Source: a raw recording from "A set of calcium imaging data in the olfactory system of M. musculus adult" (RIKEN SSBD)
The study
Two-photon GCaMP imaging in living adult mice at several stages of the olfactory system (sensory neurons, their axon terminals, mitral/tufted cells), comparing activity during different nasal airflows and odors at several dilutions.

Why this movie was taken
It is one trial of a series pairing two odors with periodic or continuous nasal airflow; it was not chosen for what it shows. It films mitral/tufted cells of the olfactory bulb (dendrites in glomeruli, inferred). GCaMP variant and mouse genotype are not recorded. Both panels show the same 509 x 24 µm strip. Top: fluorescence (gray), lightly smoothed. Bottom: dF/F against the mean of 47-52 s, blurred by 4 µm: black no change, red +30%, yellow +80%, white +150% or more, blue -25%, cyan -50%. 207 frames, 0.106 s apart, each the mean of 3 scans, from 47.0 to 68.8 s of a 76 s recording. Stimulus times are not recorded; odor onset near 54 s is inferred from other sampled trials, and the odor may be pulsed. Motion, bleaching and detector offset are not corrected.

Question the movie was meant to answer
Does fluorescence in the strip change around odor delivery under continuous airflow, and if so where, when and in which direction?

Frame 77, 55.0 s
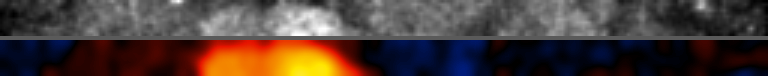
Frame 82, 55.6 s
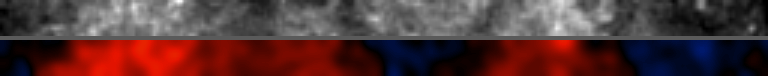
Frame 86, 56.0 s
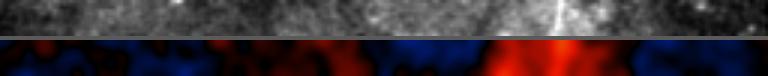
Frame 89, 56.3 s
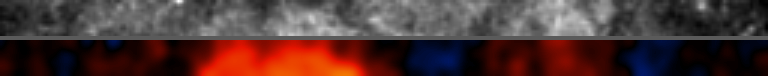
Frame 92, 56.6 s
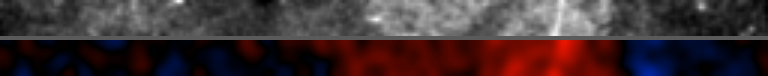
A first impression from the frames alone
Strongest responder fires in the first odor cycle and then almost drops out. Seen: this territory exceeds +100% at 55.3-55.4 s, later and larger than the first zone. It misses the next cycles, returns at only about +14% at 57.2 s, and then shows at most faint one-step rises while its neighbour keeps bursting. The earlier summary reports the same drop-out in a periodic-flow valeraldehyde trial, but ten followed cycles with benzaldehyde. Inference: the loss appears specific to odor and glomerulus, perhaps through receptor adaptation, presynaptic GABA-B/D2 suppression or growing local inhibition. Such a glomerulus would signal odor onset, while its neighbour tracks every pulse.

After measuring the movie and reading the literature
One glomerulus answers mainly an odor's first pulse
In a mouse's smell centre, one patch of output-neuron dendrites answered the first pulse of the odor valeraldehyde strongly and then almost stopped, in both trials seen, although it followed all ten pulses of a different odor in three trials.

The cause of what follows could not be tested: these movies hold no odor trace, no receptor axons and no drug.

The olfactory bulb receives each odor as a pattern of active glomeruli, and each glomerulus can respond to successive pulses in its own way. The first reader noticed one that seemed to fire once and quit. It nearly does.

The territory, about 90 µm wide, reaches about +107% at 55.25 s, later and larger than its neighbour. After that response decays, its cycle peaks are 3-14%, with one clear event of +14% at 57.16 s. Aligned to the neighbour's bursts, a remnant of about 4% remains, possibly spill. The gray panel saturates at the peak, so numbers come from the unclipped colour panel. Drift and repeated frames are excluded. Averaging three scans, or the excerpt, could not remove one territory while its neighbour continues.

The same strip appears in all five movies. The loss is present in 2 of 2 valeraldehyde trials and in 0 of 3 benzaldehyde trials, where the territory follows ten cycles. So it is not a limit of the dendrites or indicator. In 2 of 2 continuous-flow benzaldehyde trials the neighbour does the reverse, responding once and then sinking below baseline. In periodic benzaldehyde its first response does not exceed its clean-air peaks, so that trial does not show the swap.

Several measurements limit the reading. The neighbour also halves from the first to the second valeraldehyde cycle, then recovers to 40%. Another territory fades to its clean-air level during periodic valeraldehyde. A stronger first pulse meeting a high threshold therefore remains possible, at about 15%. In periodic valeraldehyde the territory keeps two thirds of its airflow rhythm while its mean falls 10%, at stable phase for the best-fitting period. Most of that rhythm disappears when the neighbours are regressed out, so survival of airflow drive is only suggestive. The neighbour's bursts are not needed for the loss, because in that trial the neighbour is itself suppressed.

Receptor adaptation and bulb inhibition, including GABA-B and D2 effects, stay open. The idea of an onset marker beside a pulse tracker fits 1 of 2 valeraldehyde trials.

The record has no paper, and the likely source was not found, although 'Fig8-S8' hints that these traces may be plotted there. The nearest result in print is PMC8474650, where 18 of 500 output measurements rose to a first odor presentation and were suppressed on later ones. Adaptation over inhalations that depends on odor and glomerulus is established (PMC8059884), as is a change after the first sniff (PMC4672005). This is a clean new example of a known kind, from one strip and apparently one animal.

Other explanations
First pulse much stronger than the rest (valve overshoot or bottle depletion), combined with a high threshold in G1: about 15% as the sole cause. For: G2 drops from 55% to 24% in cycle 2, and G4 fades to its clean-air level in periodic valeraldehyde; no concentration trace. Against: G2 then rises to 40%; in periodic valeraldehyde G4 is larger in cycle 2 (46%) than in cycle 1 (35%); in benzaldehyde G1's first response is the smallest. An overshoot specific to the valeraldehyde line is not excluded.
Lateral inhibition of G1 specifically by G2's bursts: about 4%. For: G2 leads by about 0.2 s in the main trial. Against: in periodic valeraldehyde G2 is itself suppressed, yet G1 still drops out.
Receptor-neuron adaptation: about 38%. For: known for strong odors, and G1's first valeraldehyde response is large. Against complete desensitisation: the airflow-locked rhythm in G1, if it is not spill and comes through the same receptor neurons; neither is tested.
Presynaptic GABA-B or D2 block alone: about 10%, included in the bulb-inhibition share. PMC8578712 reports that GABA-B blockade changes gain without altering inhalation-linked dynamics.
Residue or fatigue from earlier benzaldehyde trials: about 4%. Trial order of the main movie is not recorded. Against: a large first response, and normal clean-air rhythm in 102.
Motion, bleaching, averaging, excerpting or display artefact: under 1%.

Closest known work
Nearest: PMC8474650 (Storace & Cohen 2021; passages opened): in 18 of 500 two-photon output measurements, glomeruli typically rose to the first odor presentation and were suppressed by later ones, a type not seen in the input. Same: first-only response with later suppression, in output glomeruli. Differs: 3 s odor presentations with 6 s gaps and a slow first rise, against 0.6 s cycles here. What is left as new: loss within one 0.6 s cycle, and (2 of 2 continuous-flow benzaldehyde trials against one valeraldehyde trial) the opposite pattern in the adjacent territory.
PMC8059884 (Moran et al. 2021; passages opened): glutamate onto mitral/tufted tufts adapts, facilitates or is suppressed over successive inhalations, depends on odor and concentration, differs for one glomerulus across odors, and matches the calcium output. Differs: averaged glutamate data; no near-total loss after one cycle seen in the passages read. It leaves little new in the principle.
PMC4672005 (Neural Coding of Perceived Odor Intensity; passages opened): mitral/tufted odor responses change abruptly after the first sniff, mimicking lower concentration. Differs: electrode recordings in awake mice.
PMC8578712 (Moran, Eiting & Wachowiak 2021; passages opened): blocking glutamate receptors tended to reduce adaptation after the first inhalation; GABA-B blockade changed gain.
PMC6397952 (Parabucki 2019; passages opened): some mitral/tufted cells signal concentration changes between sniffs. Differs: stepped concentrations.
PMC4585128 (passages opened): habituation after 30 s odor is mainly peripheral. Differs: much slower.

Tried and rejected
Gray-panel amplitudes: rejected, because they clip at frames 79-80 and differ from the colour dF/F by a subtracted black level. Automatic half-rise times in several side movies: unreliable, from airflow rhythm or a wrong peak window, and not used. G2-driven lateral inhibition: rejected as the specific cause by periodic valeraldehyde. Simple pulse decline: not favoured by G2 and G4 early on, but G4's later fade fits it, and it was not measured directly. Complete loss of the later response: rejected, a remnant of about 4% may persist. Survival of airflow drive in G1: the flat profile across G1 and distinct phase favour it, but regression on G2 and G4 leaves 0.025-0.044 of 0.095, so it was demoted to suggestive. Role swap in all benzaldehyde trials: rejected, 2 of 3.

